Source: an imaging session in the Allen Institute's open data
# Somatostatin cells in visual cortex favour a few pictures and respond half as much when the mouse stops

Many neurons in visual cortex respond strongly to something new and fade as it repeats. The 18 inhibitory cells described here, recorded in one mouse looking at pictures it knew well, appeared as a group to do the opposite. When the picture changed and the mouse reported it, their responses fell to about a third and took nearly four seconds to climb back.

That climb looks like a circuit gradually recognising a repeated scene. The mouse's mistakes show that it has two parts. One is a brief weakening at the change itself, found for the three most effective pictures whether or not the mouse responds. The other is deeper, affects every cell, and comes when the mouse stops running to lick. Both act on cells that are surprisingly selective: some of the eight pictures drove them strongly, and one hardly at all.

## The cells and the experiment

Somatostatin-expressing (Sst) interneurons are a major source of cortical inhibition. Other work has shown that they collect excitation from surrounding pyramidal cells, through synapses that strengthen during sustained firing, and return inhibition mainly to pyramidal dendrites. They also inhibit, and are inhibited by, interneurons that express vasoactive intestinal peptide (VIP). In visual cortex, Sst cells favour large, high-contrast stimuli and VIP cells favour small or faint ones (Dipoppa et al., 2018, Neuron; Millman et al., 2020, eLife).

The cells here lay 275 micrometres deep in primary visual cortex, roughly in lower layer 2/3, of a five-month-old male mouse. They carried the calcium indicator GCaMP6f and were imaged 31 times a second in this Allen Institute session. A response means the rise in fluorescence after a picture appears, as a percentage of resting brightness. It is an indirect measure of firing.

For an hour, a natural picture flashed for 250 milliseconds every 750 milliseconds. Now and then it switched to another of eight pictures, and a prompt lick earned water. Occasionally a flash was omitted. Five minutes of grey screen came before and after the task, and ten showings of a 30-second film ended the session.

The mouse had seen these pictures in 31 earlier sessions. It ran for 77% of the task and caught 88 of 130 changes. It was also impulsive, starting to lick at 19% of repeated flashes, and at about 30% once it had waited long enough for a change, so some catches were guesses. It usually stopped running to lick. These errors supplied hundreds of stops with no change and no reward. They also postponed the next change, so that one picture lasted for as many as 192 flashes.

## The cells share a strong bias among pictures

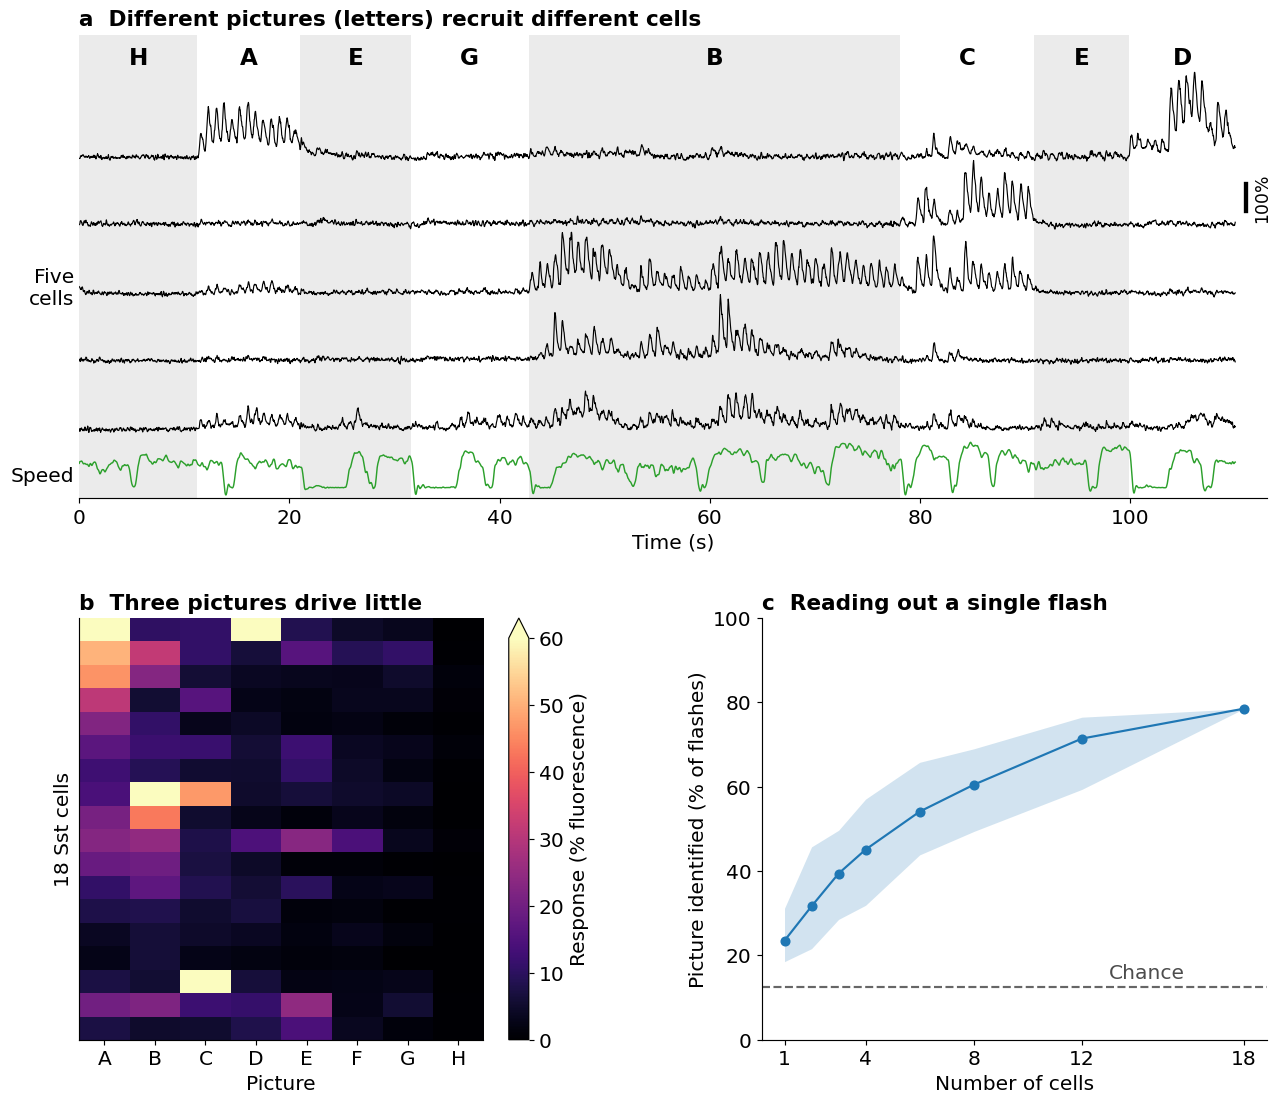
*Five example cells with running speed (a), every cell's mean response (b), and identification of the picture from random sets of cells, with their range shaded (c). Pictures are lettered from most to least effective.*

The pictures were matched in mean brightness, yet they recruited very different amounts of Sst activity. The average cell responded by 22% to picture A, 18% to B and 13% to C, but by only 3% to G and 0.4% to H. Fifteen of the 18 cells preferred A or B. At least one cell produced a detectable calcium transient on 93% of flashes of A, and on 1% of flashes of H. The ranking held when all fluorescence from the surrounding tissue was subtracted.

Within this common bias, the cells differed sharply. The median cell reached half its best response for only two pictures. One cell gave 65% to C and no more than about 7% to anything else. Another gave 70% and 66% to A and D and at most 11% to the rest.

A few cells therefore said a good deal about the screen. From a single flash, in stretches of the task not used to train the readout, one cell identified the picture 24% of the time, four cells 45%, eight cells 61% and all 18 cells 79%. Chance was 12.5%. The cells' average activity alone gave 34%, so the identity of the active cells mattered greatly.

Pictures that drove these cells strongly were no easier for the mouse to detect. It caught 15 of 16 changes to the weak picture G and 12 of 18 to H, but only 4 of 16 to A. Across all eight pictures, response size did not predict success (rank correlation −0.14).

The shared bias probably reflects how much contrast each picture places in the part of the visual field that this patch of cortex serves. The pictures were not available to test that. The differences between cells suggest that each draws on its own sample of pyramidal cells, with a firing threshold that sharpens modest preferences.

## Every cell weakens when the mouse stops

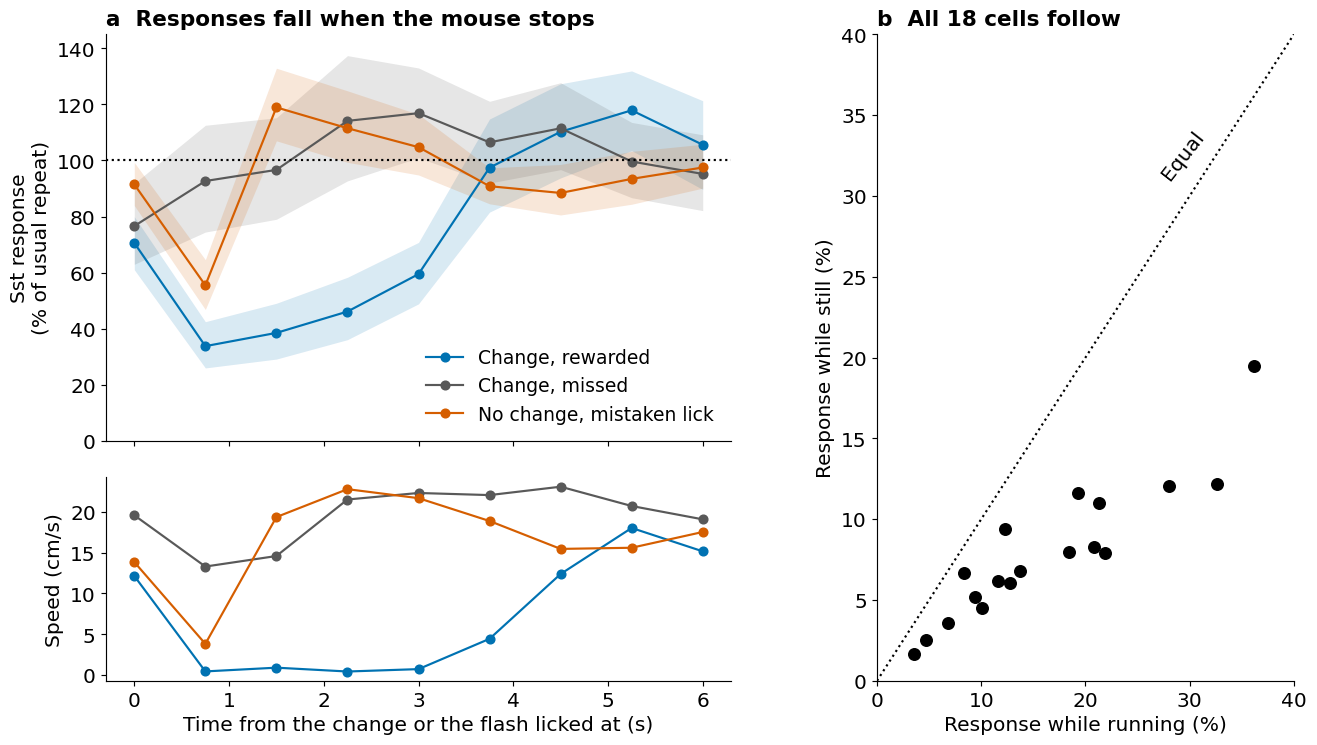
*Population response and running speed after rewarded changes, missed changes and mistaken licks, with 95% intervals (a). Each cell's response to repeated pictures during running and stillness (b). Both use the five effective pictures, A to E.*

After a correct lick the mouse stood and drank for about three seconds. Over the three flashes following the change, the cells gave 40% of their usual response to the same picture (95% interval 32–49%, 50 changes). All 18 were weakened. The population was back at 98% by the fifth flash, 3.75 seconds after the change. The picture could be identified from the cells on 84% of flashes during running, but on only 56% during drinking.

When the mouse missed a change and mostly kept running, this trough was absent. The same three flashes gave 101% of the usual response (30 changes). Misses were concentrated on two pictures, but the difference between hits and misses had the same sign for each of the five.

Mistaken licks gave the complementary result. With no change and no water, a brief stop cut the next response to 56%. One flash later the mouse was running again and the response was 119%. The strength of the Sst response can thus halve and recover in a second and a half.

Among repeated flashes generally, responses during stillness were 47% of those during running, and between 44% and 51% in every quarter of the hour. Most of the increase came between standing and about 10 centimetres per second. Pupil diameter was only about 4% smaller during stops. Resting fluorescence did not fall during drinking, which argues against the cells simply moving out of focus.

Stopping accounts for most of the trough. The 34 still flashes with no licking nearby gave 53% of the running response, so the loss did not require licking. Responses during drinking were 91% of those during unrewarded stops (interval 70–119%), and about 80% of what speed, licking, pupil size, gaze and brain motion predicted. Any extra effect of reward was therefore modest. Recovery did begin before running resumed: at the fifth flash the cells gave 76% of their usual response if the mouse was still standing, and 130% if it had set off.

Running is known to boost Sst responses to large stimuli (Dipoppa et al., 2018). The likely mechanism is that it raises the visual responses of the pyramidal cells that feed them, perhaps helped by neuromodulators.

## A change weakens most cells, but only for the strongest pictures

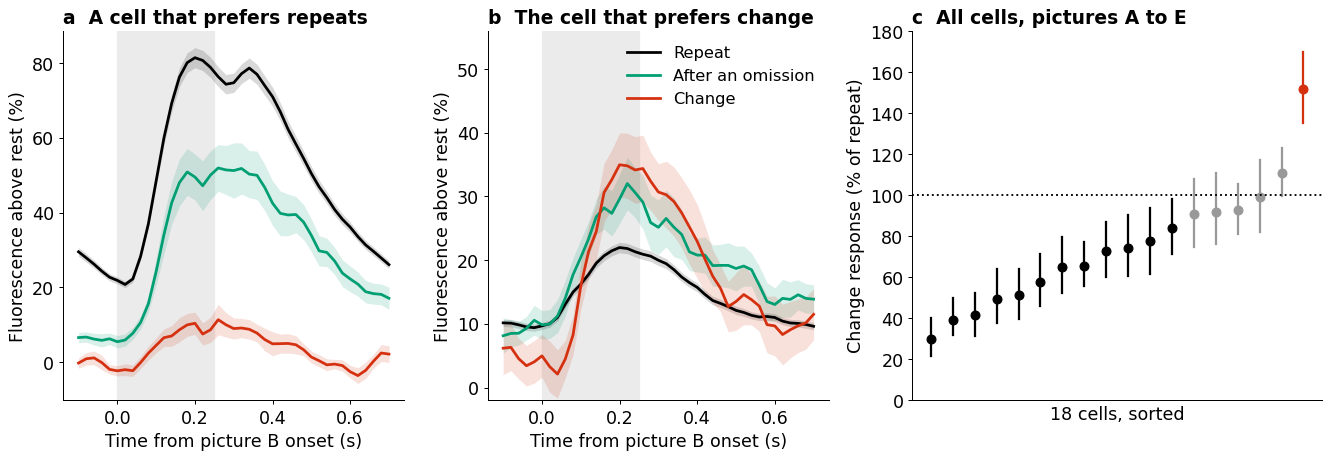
*Two contrasting cells responding to picture B, with the flash shaded grey (a, b). Repeats start on calcium left from the previous flash. Each cell's response to a change, relative to repeats after allowing for behaviour and for that fading calcium, with 95% intervals (c). Black cells are reliably weaker and the red cell reliably stronger.*

The first flash of a new picture evoked 74% of the response that it evoked as a repeat (interval 66–83%, 83 changes to pictures A to E). The deficit was present within 200 milliseconds, well before the typical lick at 460 milliseconds. It remained, at 77%, after allowing for running, licking, pupil, gaze and motion. It was similar for changes the mouse caught (71%) and missed (77%), so it did not appear to signal the decision.

The average hides a wide spread. Allowing also for calcium still fading from the previous flash, twelve cells were reliably weakened, to between 30% and 84% of their repeat response. Five showed no clear difference. One was strengthened, to about 150%. It also responded more after an omission, as an ordinary adapting cell would. A cell's place on this scale was stable between separate halves of the trials (correlation about 0.9).

A pause in stimulation reproduced only part of the weakening. After an omission, the returning picture evoked 87% of the usual population response, again allowing for fading calcium. A changed picture evoked only 79% as much as that returning one. Nor was the first response rescued when the preceding picture had been a strong one. Whatever favours repeats seems specific to the picture, and part of it survives 1.25 seconds of grey.

Three observations limit this reading. First, the effect depended on the picture: changes evoked 51% for B, 54% for C and 83% for A, but 100% for D and 119% for E. For the weak pictures F and G it reversed, to about 160% and 140%, perhaps partly through carry-over from a stronger preceding picture. Second, responses did not keep growing with repetition. During running they were much the same after forty flashes as after six. Third, the diffuse signal from labelled axons and dendrites around the cells did not weaken at a change. It stood at 113% of its repeat response, although it halved during stops just as the cell bodies did. Total Sst inhibition in this tissue may therefore not fall at a change. Fibres from Sst cells at other depths could behave differently.

In other work, Sst cells in layer 4 became more active as a grating grew familiar over days, with the difference emerging after stimulus onset (Hayden et al., 2021, Journal of Neuroscience). Sst cells also divide into those that weaken and those that strengthen during a sustained stimulus (Heintz et al., 2022, Nature Communications). Here, a plausible mechanism is that each flash briefly strengthens the excitatory synapses used by that picture, so a new picture arrives through unprimed ones. Transient inhibition triggered by the change would also fit.

## Without a picture, the cells are almost silent

On the grey screen, the average cell produced 0.5 detectable calcium transients per minute before the task and 0.1 after it, against 7.4 during the task. Running on grey shifted mean fluorescence by less than 0.3%. Running therefore scaled a visual response but supplied little drive by itself. Dipoppa and colleagues did find that running raised Sst activity on a grey screen, and low firing rates may have escaped detection here.

None of the cells responded to the 147 omitted flashes. The mouse noticed the disruption, licking at 49% of the flashes that followed an omission, yet the population gave those flashes no extra response. VIP cells in this task do the reverse: they are suppressed by familiar pictures and ramp up during omissions (Garrett et al., 2020, eLife). The two patterns fit mutual inhibition between the classes, though VIP cells were not recorded here.

## One picture recruits the cells late

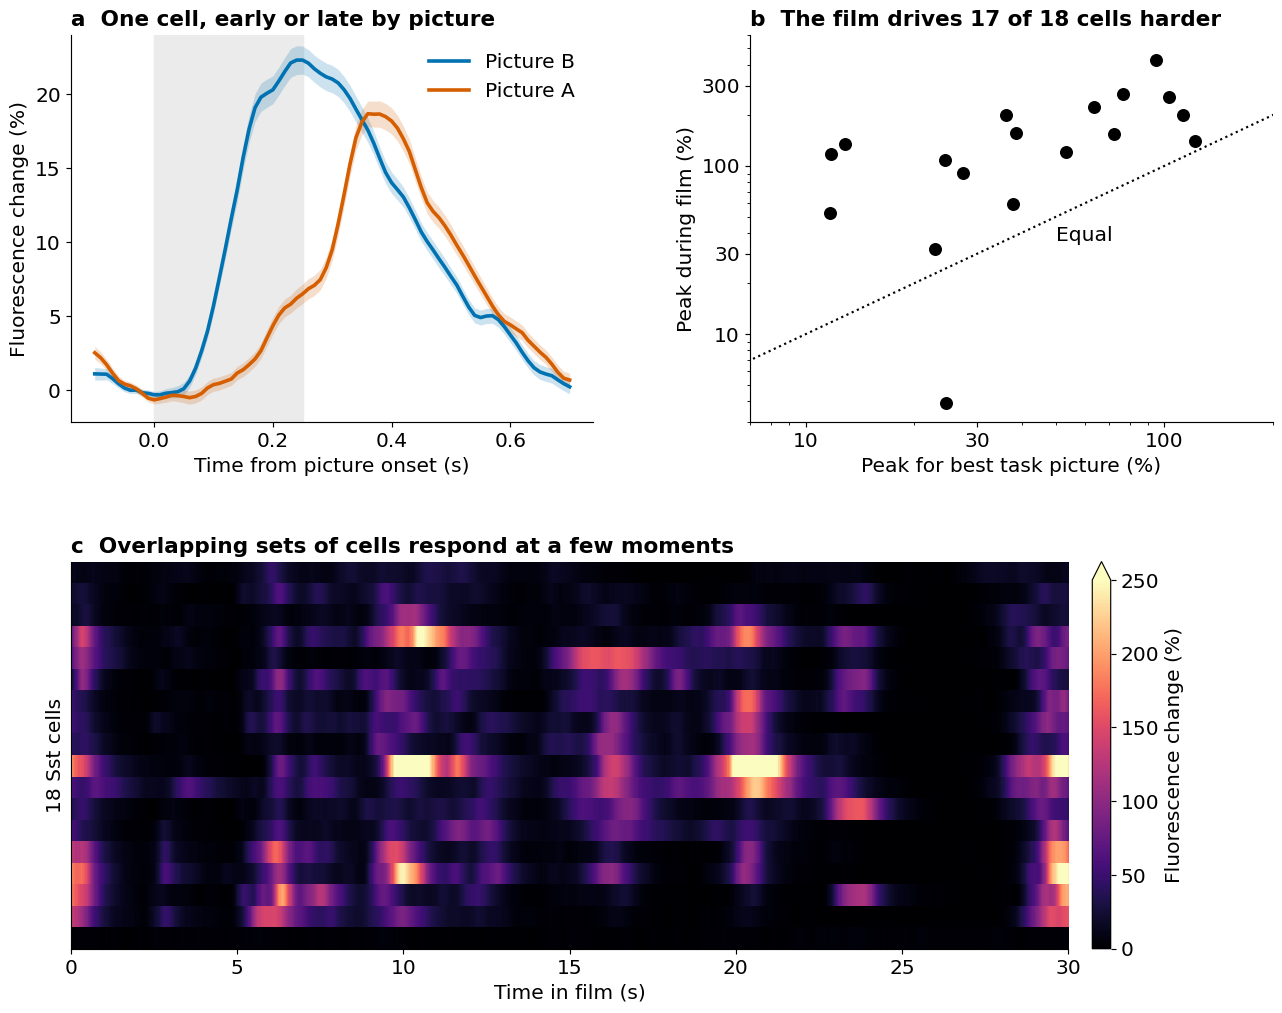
*One cell's response to two pictures, with the flash shaded grey (a). Each cell's average peak in the film against its average peak in the task (b). Mean activity over ten showings of the film (c).*

Response timing depended on the picture as well as the cell. Among 12 cells driven by both A and B, fluorescence reached half its peak at a median of about 100 milliseconds for B and 180 milliseconds for A. Ten of the 12 were later for A. The most effective picture was thus a slow one, so stronger drive did not mean earlier firing.

Picture A also produced a surge as it disappeared. Five cells gained a further 10–17% in fluorescence within about 100 milliseconds of its end. No other picture produced a late rise above about 5% in any cell. The illustrated cell reached half its peak at 130 milliseconds for B but at 300 milliseconds for A, when the screen was already grey. Another responded promptly to C, yet responded to A only after it had gone.

These cells probably inherit both onset and offset signals from their excitatory inputs, in a mixture set by the local pattern of light and dark. Because every flash had the same length, a true offset response cannot be distinguished from a very delayed onset response.

## A film drives the cells harder than the pictures do

On average, the film drove 17 of the 18 cells harder than their best task picture did. The median cell's peak was 3.4 times larger, or 2.7 times when compared with running late in the task, just before the film. The average cell produced 40 transients per minute. Ten cells did reach their average film peak on occasional flashes. But two that peaked at only 12–13% in the task exceeded 100% in the film. From the task alone, they would have seemed barely visual. One other cell, which did respond to pictures, ignored the film.

Activity gathered at about six moments in the 30 seconds, each recruiting a different, overlapping set of cells. These patterns recurred between showings, with a median correlation of 0.63 for single cells.

Running cannot explain the film's advantage, because the mouse ran for only 27% of it. At matching moments of the film, stillness left 86% of the running response (interval 58–111%), so the halving seen in the task may not be general. Some of the advantage comes from calcium accumulating during longer stimulation. Even so, the fastest rise over 300 milliseconds was 1.8 times larger than for pictures in the median cell. Sustained, moving input should suit synapses that strengthen with continued firing. The film also offers many more images and was less practised, so the cause remains open.

## Cells fluctuate together when a picture drives them

Responses to the same picture varied from flash to flash, and the cells shared some of that variation. After allowing for measured behaviour and subtracting surrounding fluorescence, the average pair correlated at 0.22 during picture A and 0.02 during H. Shuffled timing gave values within about 0.01 of zero. Cells with similar picture preferences were more strongly coupled (rank correlation 0.35), whereas distance within the field made little difference.

Part of this is expected, since silent cells have little variation to share. Most of the shared variation also appeared in labelled fibres across the field, and allowing for that common signal left a correlation below 0.1 during A. But active cells did not always rise and fall as one. During picture C, four responsive cells formed two pairs, correlated at 0.54 and 0.50 within pairs and at no more than 0.11 between them. During picture B, the responsive cells were broadly coupled, including one from each pair, at 0.42. These examples were picked by inspection, although the two pairs appeared in both halves of the trials.

The simplest explanation is a fluctuating drive common to whichever Sst cells a picture recruits. The pairs hint that some pictures also activate partly independent groups of pyramidal cells, each feeding different Sst cells.

## What this suggests about the circuit

In this mouse, Sst activity depended on which picture was shown, whether it had just been shown, and what the animal was doing. The picture selected the cells and their timing. Repetition favoured most cells, but only for the three strongest pictures. During the task, running roughly doubled the response of the whole group.

If their inhibition follows their calcium signals, these cells restrain pyramidal dendrites strongly while the mouse runs in front of a picture they favour, and ease off when it stops, including for about three seconds while it collects a reward. That interval might allow rewarded pictures to modify dendritic synapses. This is speculation: the session covers 18 cells, selected for being visibly active, in one plane of one animal, and the cells they inhibit were not observed.

